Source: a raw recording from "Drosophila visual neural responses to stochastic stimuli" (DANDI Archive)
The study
The authors alter ion channel expression in single cell types of the fly's motion-detection circuit and ask how the timing of excitatory and inhibitory inputs relates to the speed tuning of the direction-selective neurons T4 (light edges) and T5 (dark edges). T4 receives excitation from Mi1 and Tm3 and inhibition from Mi4 and CT1.

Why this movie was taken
It is one of many recordings made to compare T4/T5 responses across genotypes; it was not chosen for what it shows. By its label (T4T5_GC6f_Mi1), this living female fly is a genetic control: Mi1 driver, no manipulation. Two-photon imaging (930 nm) of the optic lobe; T4 and T5 express GCaMP6f, brighter when calcium rises. Left: fluorescence, fixed contrast. Right: dF/F against each pixel's 25th percentile in this clip, black -31.8%, white +585.8%, dim pixels damped. Visual stimuli were used in the session, but those shown in this clip are not stored. Raw frames 1-780 of 11199, 4 averaged per frame: 195 frames, 0-59.69 s, about 0.31 s apart, taking 13 Hz as correct (the series header says 3 Hz). Averaging blurs fast events. Frames appear already motion-corrected, so black margins or jumps may occur; stripes or uniform flicker are probably stray stimulus light. Scale not recorded; orientation may be rotated or mirrored.

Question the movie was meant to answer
Does calcium in T4 and T5 neurons of this control fly change during the clip, and if so, when and where?

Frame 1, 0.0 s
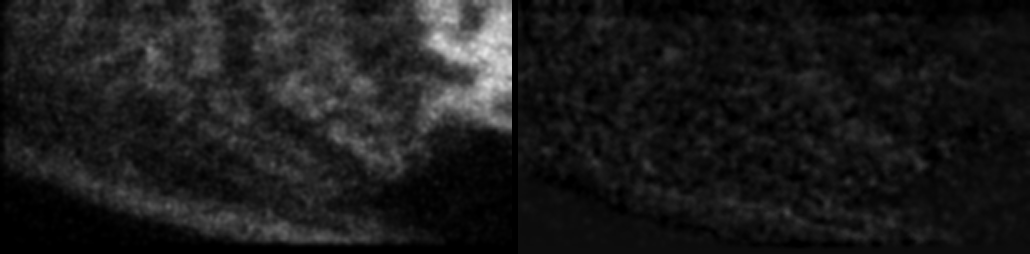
T4 and T5 are the first strongly direction-selective neurons in the fly's motion pathway. T4 dendrites in the medulla detect moving light edges and T5 dendrites in the lobula detect dark ones; both send axons to the lobula plate, where four layers each represent one direction of motion. In T4, excitation from Mi1 and Tm3 must be timed correctly against inhibition from Mi4 and CT1, and that timing is thought to help set which speeds the cell prefers. This fly carries the Mi1 driver without a channel manipulation, so its responses serve as the reference for an intact circuit. GCaMP6f reports calcium in T4 and T5 together, so a response here cannot by itself be assigned to either type.

At the start the population looks quiet. The labelled neurites form a patchy, roughly banded neuropil with a thin curved strip along its margin and a much brighter mass at one corner, yet dF/F is near baseline everywhere, with only grain-sized fluctuations expected from photon noise. The bright mass therefore probably reflects dense processes or high indicator expression, not a calcium response. The bands may be lobula plate layers and the strip another T4/T5 neuropil layer, but the frame alone cannot settle this.

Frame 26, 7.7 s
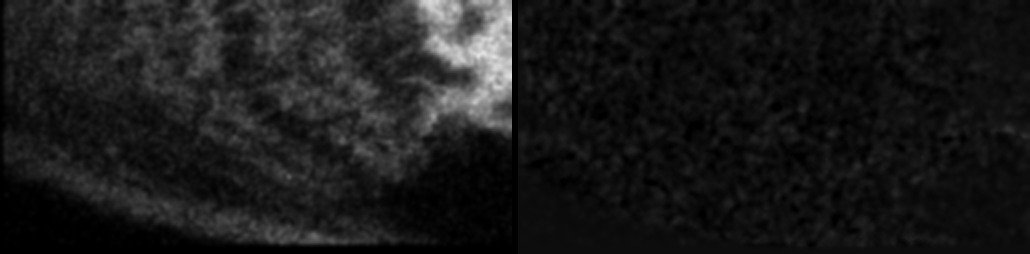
T4 and T5 rest through nearly all of these 7.7 s, after one weak, brief response just after recording starts. At 0.3 s calcium rises in the strand beside the bright mass and in scattered foci in the upper neuropil, roughly doubling at the brightest points. By about 1 s most of it has faded. The pattern is confined to particular neurites, so it is more likely calcium than a change in illumination; a light change at the start of recording may have triggered it.

After that no layer or group of neurites develops a sustained rise. In other work, each T4/T5 subtype responds selectively to light or dark edges moving in one direction (PMC5582866). Scattered light in unlabelled tissue also stays constant to 7.7 s, so the quiet probably means that no effective motion is reaching this patch of the retinotopic map.

Otherwise the only conspicuous dF/F signals are thin streaks along sharp tissue borders, which come and go as the brain shifts slightly. A fine neurite beside the bright mass also becomes clearer, more likely through a small focus change than through activity.

One qualification to the earlier note: a flat dF/F rules out a changing response in the bright mass, but not steadily high calcium, so expression level remains only the likelier explanation.

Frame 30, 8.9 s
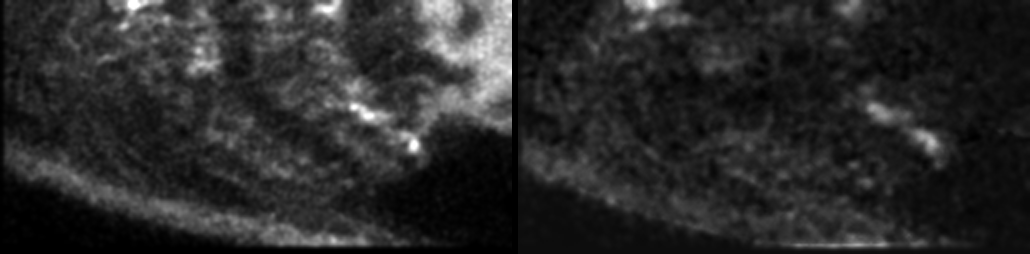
T4/T5 neurons leave rest: calcium rises in selected neurites within about a second, the first strong response of the clip. It begins as a faint focus at the upper edge of the neuropil at 8.0 s. That focus peaks near 8.3 s and fades while neighbouring foci rise. A narrow strand beside the bright mass starts weakly at 8.3 s, then climbs to several times baseline by 8.9 s. The adjacent tissue holds its position, so brain movement cannot explain these rises.

Scattered light in unlabelled tissue steps up at the same moment, 8.0 to 8.6 s, so the visual field is probably brightening. A light edge would drive T4 rather than T5. The staggered, local activation probably means that such a pattern is reaching different points of the retinotopic map in turn, recruiting only cells whose inputs match its direction.

The marginal strip roughly doubles its signal along much of its length, too large a change to be the scattered light itself, so it is probably responding; its sharp edge streak is still displacement. If the light is increasing, the strip could hold T4 dendrites in the innermost medulla layer. The bright mass does not respond, in keeping with high indicator expression there.

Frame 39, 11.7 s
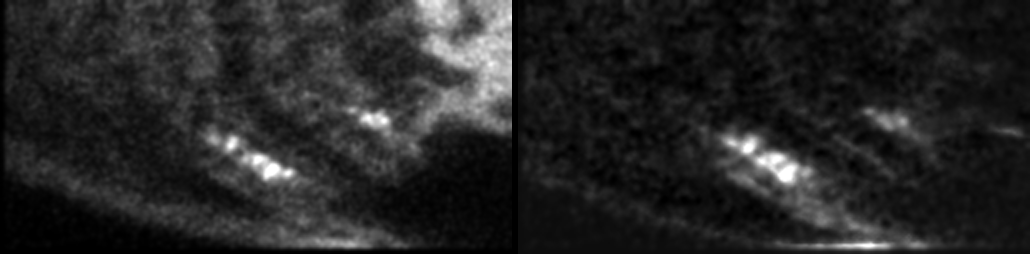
The first T4/T5 response ends and a second, stronger one follows, led by a probable axon bundle. In the strand beside the bright mass calcium peaks at 9.2 to 9.5 s, is about half by 10.2 s and nearly gone by 10.8 s; foci at the upper edge follow the same course. The far end of the marginal strip reaches about three times its resting signal at 9.5 s, as thin curved neurites above it brighten. The central band is already moderately active, so the two responses share some neurites. This fall probably combines loss of effective drive with calcium clearance and GCaMP6f's own decay.

At 11.1 s thin neurites running from the near end of the strip toward the central band brighten together with the band's first beads. By 11.4 s the beads are at several times baseline and by 11.7 s they form a bright row, probably neighbouring axon terminals recruited together. The neurites peak at 11.4 s and are probably axons that link strip and band.

A smaller focus returns on the first strand, first at its lower end and then higher up. That strand runs parallel to the band, so the two could be separate lobula plate layers or different retinotopic positions driven at the same time.

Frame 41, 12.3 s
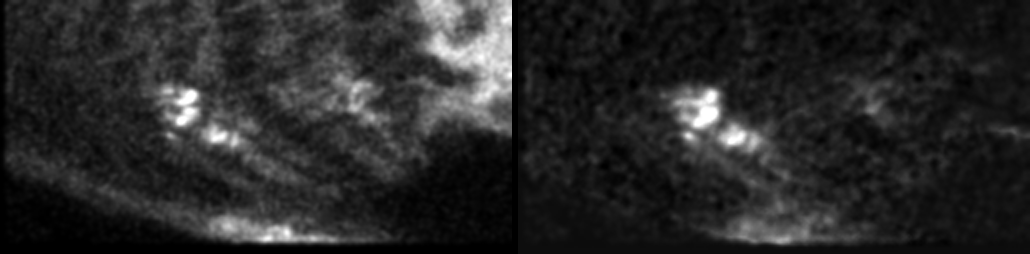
The second T4/T5 response now travels along the central band: calcium rises in successive groups of terminals, away from the end nearest the marginal strip. The beads at that end, brightest at 11.7 s, are largely spent by 12.0 to 12.3 s as their neighbours peak. By 12.3 s those neighbours are fading and a cluster farther along, only faint at 12.0 s, is bright. The beads keep their positions, so activity is moving through fixed neurites, not tissue through the field.

Because the neuropils are retinotopic, this probably reflects a moving feature crossing neighbouring receptive fields, each column briefly active and then released. Spread of calcium within one neurite is less likely across so many separate beads. Scattered light takes a second step upward as the wave runs, which suits a light edge and therefore T4.

The weaker focus on the first strand shifts the same way as it fades, suggesting a shared stimulus. The axon bundle that lit first is now dimming at its strip end, while a thin strand beneath the band is still active. The marginal strip brightens inside its edge to about three times its resting signal by 12.3 s, so this is a true response and not displacement of its border.

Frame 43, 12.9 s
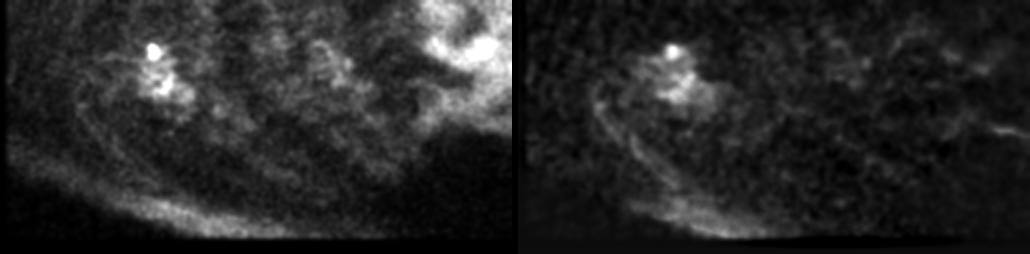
The travelling T4/T5 response reaches the far part of the central band and begins to die out, while further axons that probably feed it become visible. The cluster nearer the start of the band collapses by 12.6 s as the one beyond it peaks and extends; by 12.9 s that cluster is fading too, leaving a single bright bead farther on. A small bead just below keeps its place while it dims, so tissue shift cannot account for this progression.

Thin neurites rise in calcium at 12.6 s and stay up at 12.9 s, running from the marginal strip and curving toward the active end of the band. The active patch in the strip moves the same way, from the part near the start of the band to parts farther along, and reaches more than three times its resting signal. Strip, axons and beads thus advance together, as expected if the strip holds dendrites and the band holds axon terminals of the same retinotopic columns. Scattered light has been rising through this response, so these are probably T4 cells: dendrites in the innermost medulla layer, terminals in one lobula plate layer (PMC6797552, PMC5582866). Activity on the first strand has nearly gone.

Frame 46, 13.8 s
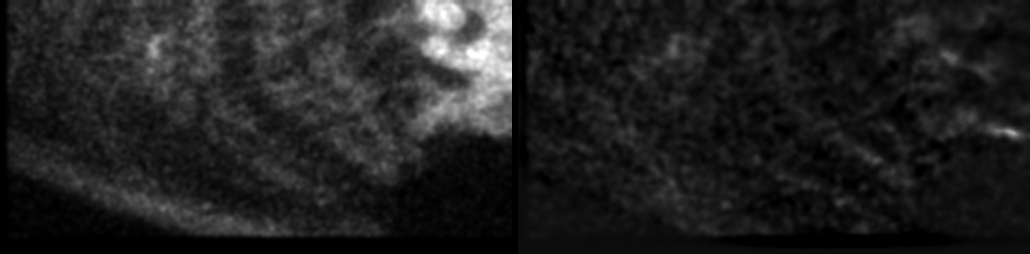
The second T4/T5 response ends: calcium falls back almost to rest in the band, the thin neurites and the marginal strip, and no cluster farther along takes over. The main cluster loses most of its signal by 13.2 s, while the bright bead at its far end declines more slowly and leaves only a trace at 13.8 s. That lag fits the bead being recruited last or having reached higher calcium. The decay over a few hundred milliseconds is what calcium clearance plus GCaMP6f kinetics would give once drive stops.

Labelled neuropil continues beyond the last bead, so the wave did not simply run out of visible tissue. The feature probably stopped, changed direction, or moved to columns outside this optical plane.

The strip and curved neurites fade largely together with the cluster, strengthening the case that they belong to the same responding cells. Streaks around the bright mass grow as its outline shifts, so they are more likely displacement or focus change than activity.

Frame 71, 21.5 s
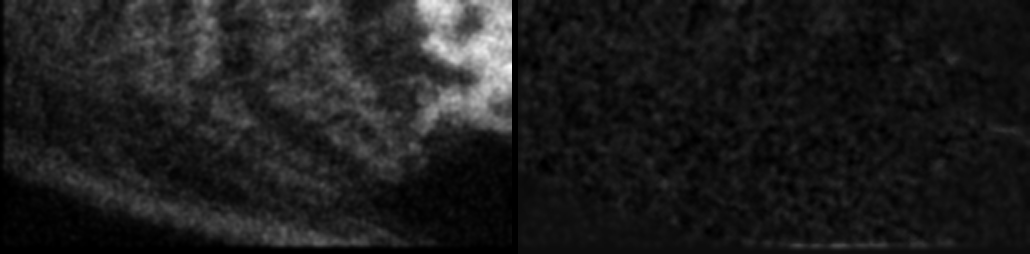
T4 and T5 return to rest and stay there for almost 8 s, although the visual field is probably still bright. The last trace of calcium at the far end of the central band is gone by about 15 s. After that neither band nor the marginal strip shows a clear rise, with no visible rebound or sustained afteractivity. One thin curved neurite near the strip stays faintly visible until about 20 s; it wavers without any matching activity in the band, so a small focus shift is likelier than calcium.

Scattered light in unlabelled tissue remains raised throughout this quiet, well above its level before the first response. Light by itself therefore does not hold these neurons active. This fits cells that respond only while suitable motion crosses their receptive fields, and suggests that the pattern has stopped or moved out of this part of the map. A response as long as the earlier ones should have been noticed, but a very brief one could be missed.

The streaks beside the bright mass shrink and a new one appears along the strip's outer edge as the tissue drifts, supporting displacement rather than calcium as their cause.

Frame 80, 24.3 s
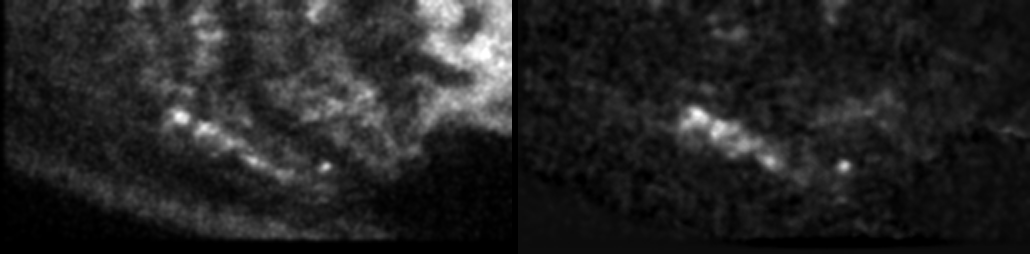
T4/T5 neurons enter a third response after the long rest, and this time it comes as the field darkens. Scattered light begins to fall near 22 s, with weak rises at the upper edge of the neuropil at 22.2–22.5 s. At 23.1 s two sites light together: beads at the end of the central band nearest the marginal strip, and neurites bordering the dark gap below the bright mass. Both are strong by 23.4 s. The second is nearly gone by 24.0 s, while the first spreads into successive beads leading away from the strip; by 24.3 s its starting end has faded and the far end is brightest. One separate bead stays lit in place, so tissue movement cannot explain the sequence.

The wave follows the same band in the same direction as the second response, so cells with the same direction preference are probably responding again. The falling light now favours T5, which detects dark edges and sends its axons to the same lobula plate layer as T4 cells of that preference (PMC5582866).

The marginal strip shows only a faint patch at 22.8 s and no matching rise, whereas it strongly accompanied the second response. That is what T4 dendrites should do when a dark edge drives T5 instead, so the silence fits the proposed strip-to-band pairing.

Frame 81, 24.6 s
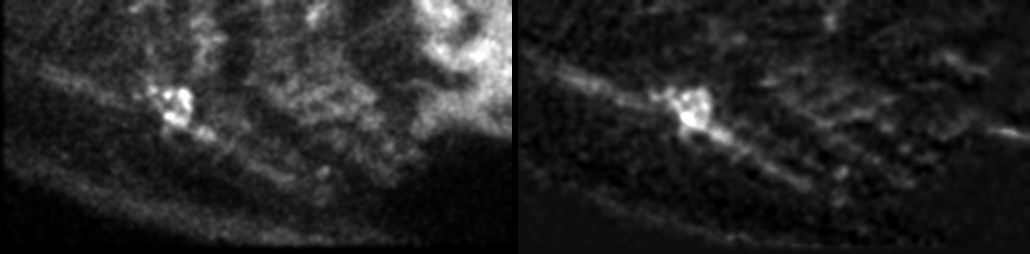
T4/T5 activity keeps travelling along the third strand: calcium peaks in a compact cluster at its far end while the beads behind it decline. The middle beads and the separate bead lose most of their signal in about 0.3 s. The cluster now reaches higher dF/F than any bead had in the previous frame, and a smoother stretch of neurite beyond it, nearly silent before, also rises. This continues the same order of recruitment and fits a feature entering the receptive fields of the next columns.

The cluster outlines small unlabelled gaps, probably the branches of one or a few terminal arbors wrapped around other cells' processes. The smooth stretch may be axons feeding the strand or a weakly driven part of it.

The bright mass changes outline and streaks appear across quiet neuropil, so a small focus or position shift may contribute to the new shape, though it hardly explains so large a rise at the advancing end.

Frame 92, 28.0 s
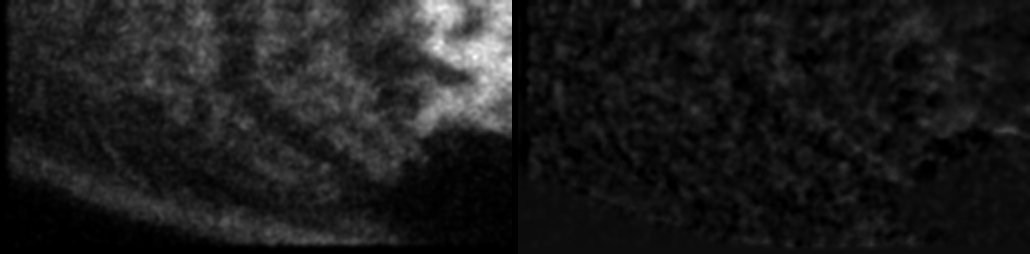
The third T4/T5 response ends: calcium in the far cluster peaks at 24.9 s, falls by nearly half by 25.2 s, is weak by 25.8 s and is nearly at rest by 26.5 s. The signal that remains at 25.2 s lies slightly farther along the band, while a small bead near its starting end keeps its place. Recruitment therefore probably advanced a little more before drive stopped, although a clear local tissue shift at 24.9–25.5 s could contribute.

The smooth stretch beyond the cluster fades with it and never becomes a bright cluster of its own, so it was more likely feeder axons than the next columns in the sequence. It approaches from the side away from the marginal strip. Since the strip stayed silent, these are probably T5 axons arriving from the lobula. Across the dark gap, one focus rises to over 200% dF/F at 24.9 s and another, nearer the upper edge, peaks at 25.2–25.5 s, so activity also moved through a second site before it decayed.

By about 26 s scattered light is back at its level before the first response, and by 28.0 s dF/F is flat, with no rebound. This fits a dark edge that has finished crossing the field, followed by calcium clearance. The fine parallel streaks at 26.8 s follow tissue borders and vanish quickly, so they are probably displacement.

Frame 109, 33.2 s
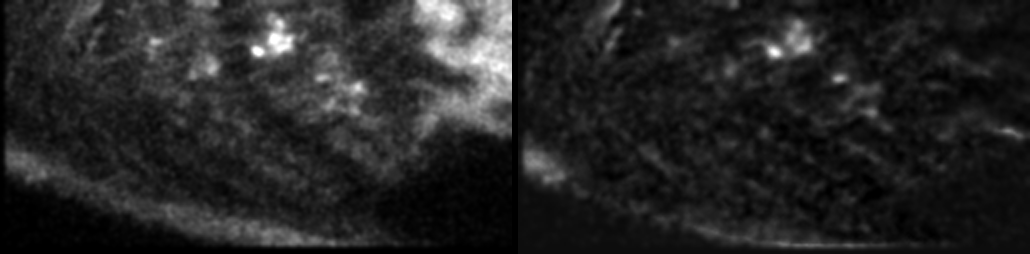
T4/T5 neurons begin a fourth response after about six seconds at rest, as scattered light rises again and the field probably brightens. Thin neurites at the far side of the upper neuropil and the far end of the marginal strip lead, from about 32.3–32.6 s. The far end of the strip roughly doubles by 32.9 s and rises further by 33.2 s, while a compact cluster in the upper neuropil climbs from weak to about four times baseline in the same 0.3 s. Separate, weaker beads also light up on the side toward the bright mass, and fainter ones toward the strip. The tissue edges shift a little at the same moment, but that could hardly create such bright, isolated beads in neuropil that was dim and even.

Several spaced sites active at once probably mean that motion is driving multiple columns or more than one lobula plate layer. No travel can be read from this onset yet.

The strip brightens across its thickness, so it is a real response, whereas the thin line farther along its outer edge fits displacement. Strip activity with rising light, after its silence when light fell, supports the idea that it holds T4 dendrites. Their lead over the bright terminals is what the signal's path from dendrite to axon would predict, although the sampling is coarse.

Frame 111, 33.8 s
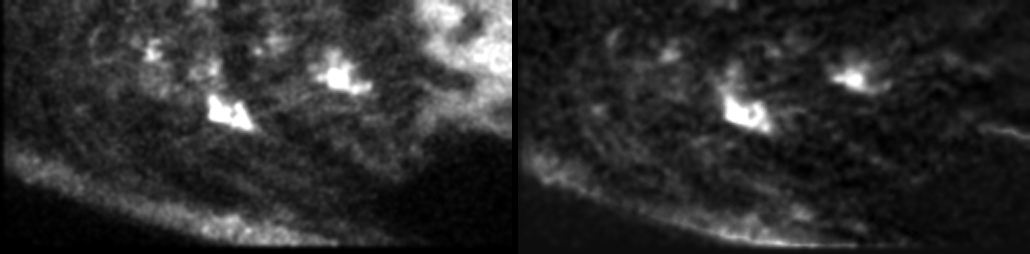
The fourth T4/T5 response is now travelling through fixed neurites, in the opposite direction to the second and third responses. Calcium in the upper cluster holds through 33.5 s, then falls to about a third by 33.8 s. A neighbouring cluster on the side toward the marginal strip peaks at 33.5 s and fades as the neurites just below it surge to at least the display limit, nearly 600% dF/F. They surround a small dark gap, probably another cell's process enclosed by terminal branches. Activity thus heads toward the end of the neuropil from which the earlier waves set out, and most of it lies on a strand just inside the central band, nearer the bright mass. Neighbouring lobula plate layers are tuned to opposite directions (PMC5582866), so a reversed edge has probably switched activity from one layer to the next. Toward the bright mass, scattered beads give way to one compact, strong focus.

In the marginal strip, the far end stays active while patches farther along brighten to about three times their resting signal, so the strip wave has also reversed. Thin curved neurites between strip and clusters become visible at 33.5 s and dim by 33.8 s. All this supports T4 dendrites in the strip feeding terminals in the strand, although displacement contributes along the strip's outer edge.

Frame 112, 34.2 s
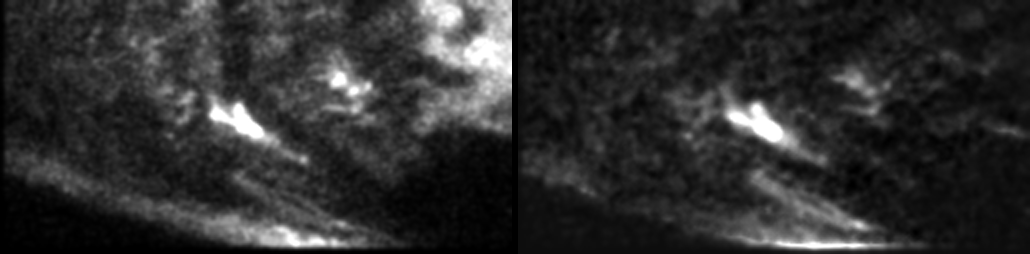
The fourth T4/T5 response advances one step further, and the likely wiring behind it becomes visible. Calcium stays at or above the display limit in the main cluster, but its active part shifts away from the earlier upper clusters and a thin tail ending in a small bead lights up ahead of it. This fits recruitment of the next columns, with the small gap in the cluster now filled by active or slightly displaced branches. Toward the bright mass, the compact focus loses about half its signal within 0.3 s while beads just beyond it begin to rise, so activity is also moving along that strand, in the same direction.

A bundle of nearly parallel neurites also rises between cluster and marginal strip, converging on the strip where its activity has moved. These are probably axons of the responding T4 cells, strengthening the dendrite-to-terminal pairing, but no continuous link to the cluster is visible. Tissue shift, evident in the stronger streak on the strip's outer edge, may have brought part of the bundle into view.

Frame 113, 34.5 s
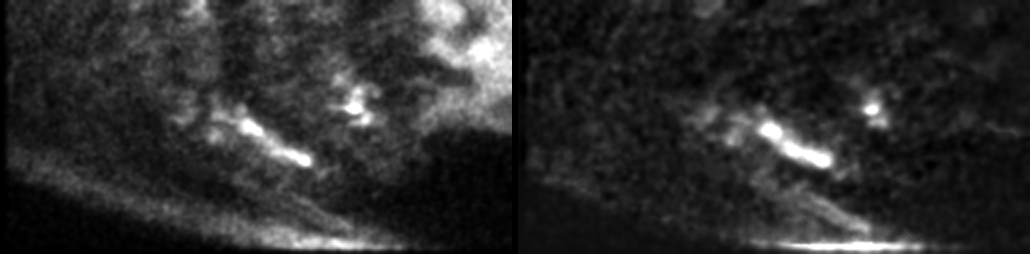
The fourth T4/T5 response advances another step along its strand, recruiting the neurites that had only just begun to respond. The thin tail and its end bead, weak 0.3 s ago, now reach the display limit, while the trailing branches of the main cluster collapse and one strong bead remains behind. The end bead rises in place, so calcium is moving through stationary neurites. The active stretch is now nearly continuous, so spread within one terminal could contribute.

The likely axon bundle argues for different cells in turn: its trailing neurites dim while those on the advancing side stay active, and strip activity shifts the same way. This is what retinotopically ordered axons would do, although tissue shift, clear in the growing streak on the strip's outer edge, may contribute.

Toward the bright mass, the beads just beyond the earlier focus more than double as that focus fades, so the second site keeps moving in parallel with the first. One edge crossing the map would do this if it drives cells in both places.

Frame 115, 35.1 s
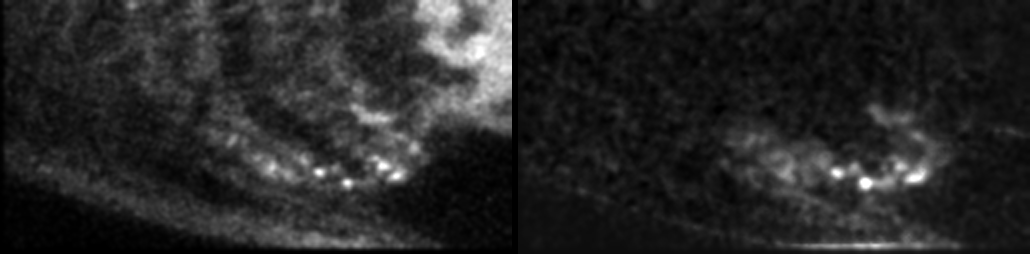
The fourth T4/T5 response keeps travelling and breaks up into separate beads, while its two active sites extend toward each other. The earlier end bead is still bright at 34.8 s as a new one lights just beyond it. By 35.1 s the first has faded, the second persists, and another bead plus a cluster at the neuropil's far edge are bright. Each bead holds its position, so this is successive recruitment of fixed varicosities. The gaps between them make spread within one terminal less likely than it seemed at 34.5 s.

At the site toward the bright mass, calcium leaves the original focus and appears in neurites curving along the neuropil edge, nearly closing an arc with the first strand. Two lobula plate layers converging at their edge could produce this if a shared moving feature drives both.

The likely axon bundle and strip dim while terminals ahead still rise, so they no longer track the wave; the next axons may lie outside this plane. The shrinking edge streak shows that tissue shift also contributes.

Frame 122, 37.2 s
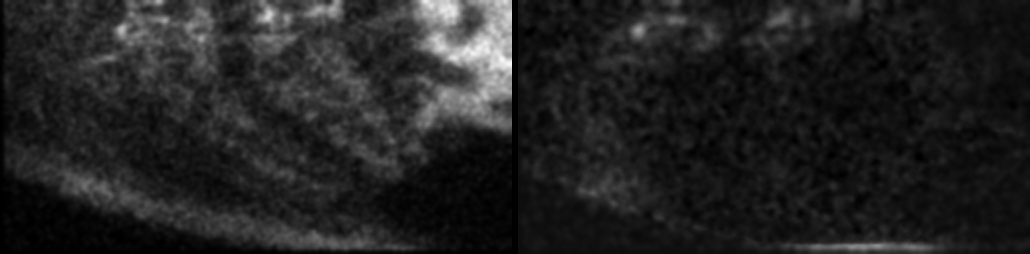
The fourth T4/T5 response ends and, after less than a second near rest, a fifth begins at the opposite side of the neuropil. By 35.4 s calcium has withdrawn to the neuropil's far edge. The last-recruited bead stays bright in place, weakens by 35.7 s and is nearly gone by 36.3 s, and no columns beyond it take over. The wave has probably run out of labelled neuropil here, unlike the second response.

New foci appear along the upper margin at 36.6 s and strengthen into separate clusters by 37.2 s, still well below the previous peak. Scattered light takes a further step up as they do, so the light edge is probably still crossing the field. The order mirrors the start of the recording: there, activity at the upper margin came before the wave through the interior; here it follows a wave in the opposite direction. One edge moving back across the same map would do this, with the quiet moment falling on columns outside this plane.

The marginal strip brightens broadly from 36.6 s in a part just in from its far end, away from where it was active at 34.5 s but near where the fourth response began. This again supports matched T4 dendrites and terminals, though a thin neurite visible between them shows little dF/F change. The persistent streak on the strip's outer edge remains displacement.

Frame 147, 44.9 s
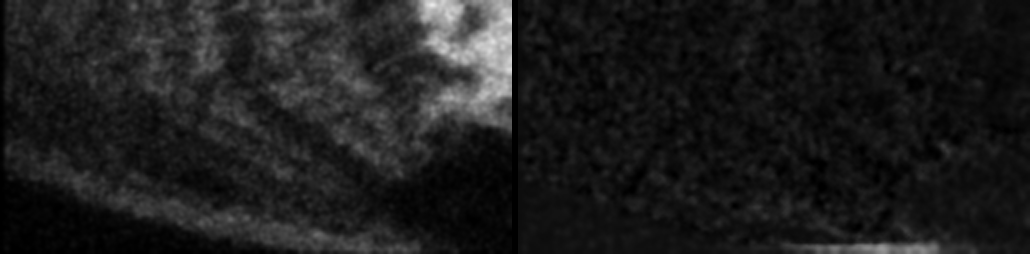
T4 and T5 end the fifth response quickly and then rest for more than six seconds. By 38.5 s the clusters along the upper margin are back in the grain. The broad rise at the matching end of the marginal strip has also gone, or left at most a faint trace. Their near-joint loss fits dendrites and terminals sharing the same drive, but it is weak evidence because the decay was fast.

No wave is seen entering the neuropil interior, unlike in the second to fourth responses. The feature probably crossed only the columns at the edge of this plane, stopped, or passed to columns outside it; a brief advance just after 37.2 s could be missed.

From then on dF/F stays flat, with no rebound, so effective motion is probably absent here again. The fine neurite near the bright mass looks sharper at 44.9 s and the streak beyond the strip thickens, more likely through tissue shift than calcium.

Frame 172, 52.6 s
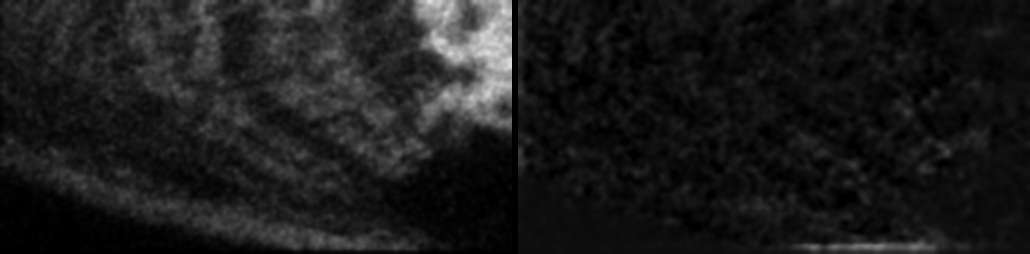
T4/T5 neurons produce a sixth response as scattered light falls, and it travels along two strands in parallel before fading slowly. It begins at 45.5 s in the upper neuropil. By 46.2 s calcium is high in a branching cluster on the strand just inside the central band, with a second patch toward the bright mass. Activity then moves through beads farther along each strand, peaking at 46.8–47.1 s on the first and near 47.4 s on the second, where both approach the neuropil's edge beside the dark gap.

The main strand and direction are those of the fourth response, whereas the light now falls instead of rising. T5 cells tuned to the direction that drove T4 there, ending in the same layer, would explain this. Two thin, parallel neurites light up at 45.8–46.2 s and fade by 47.1 s. They approach from beyond the far end of the strand, not from the marginal strip, which shows no clear rise. They are probably T5 axons from the lobula, so the strip is again silent when the field darkens.

The last beads stay in place and dim only from about 200% at 48.9–49.2 s to faint traces at 51.4 s, and the upper edge rises weakly at 50.2–50.8 s. Scattered light keeps falling until about 50 s, so a slow dark edge was probably still driving a few columns; displacement may contribute. By 52.6 s the population is almost at rest.

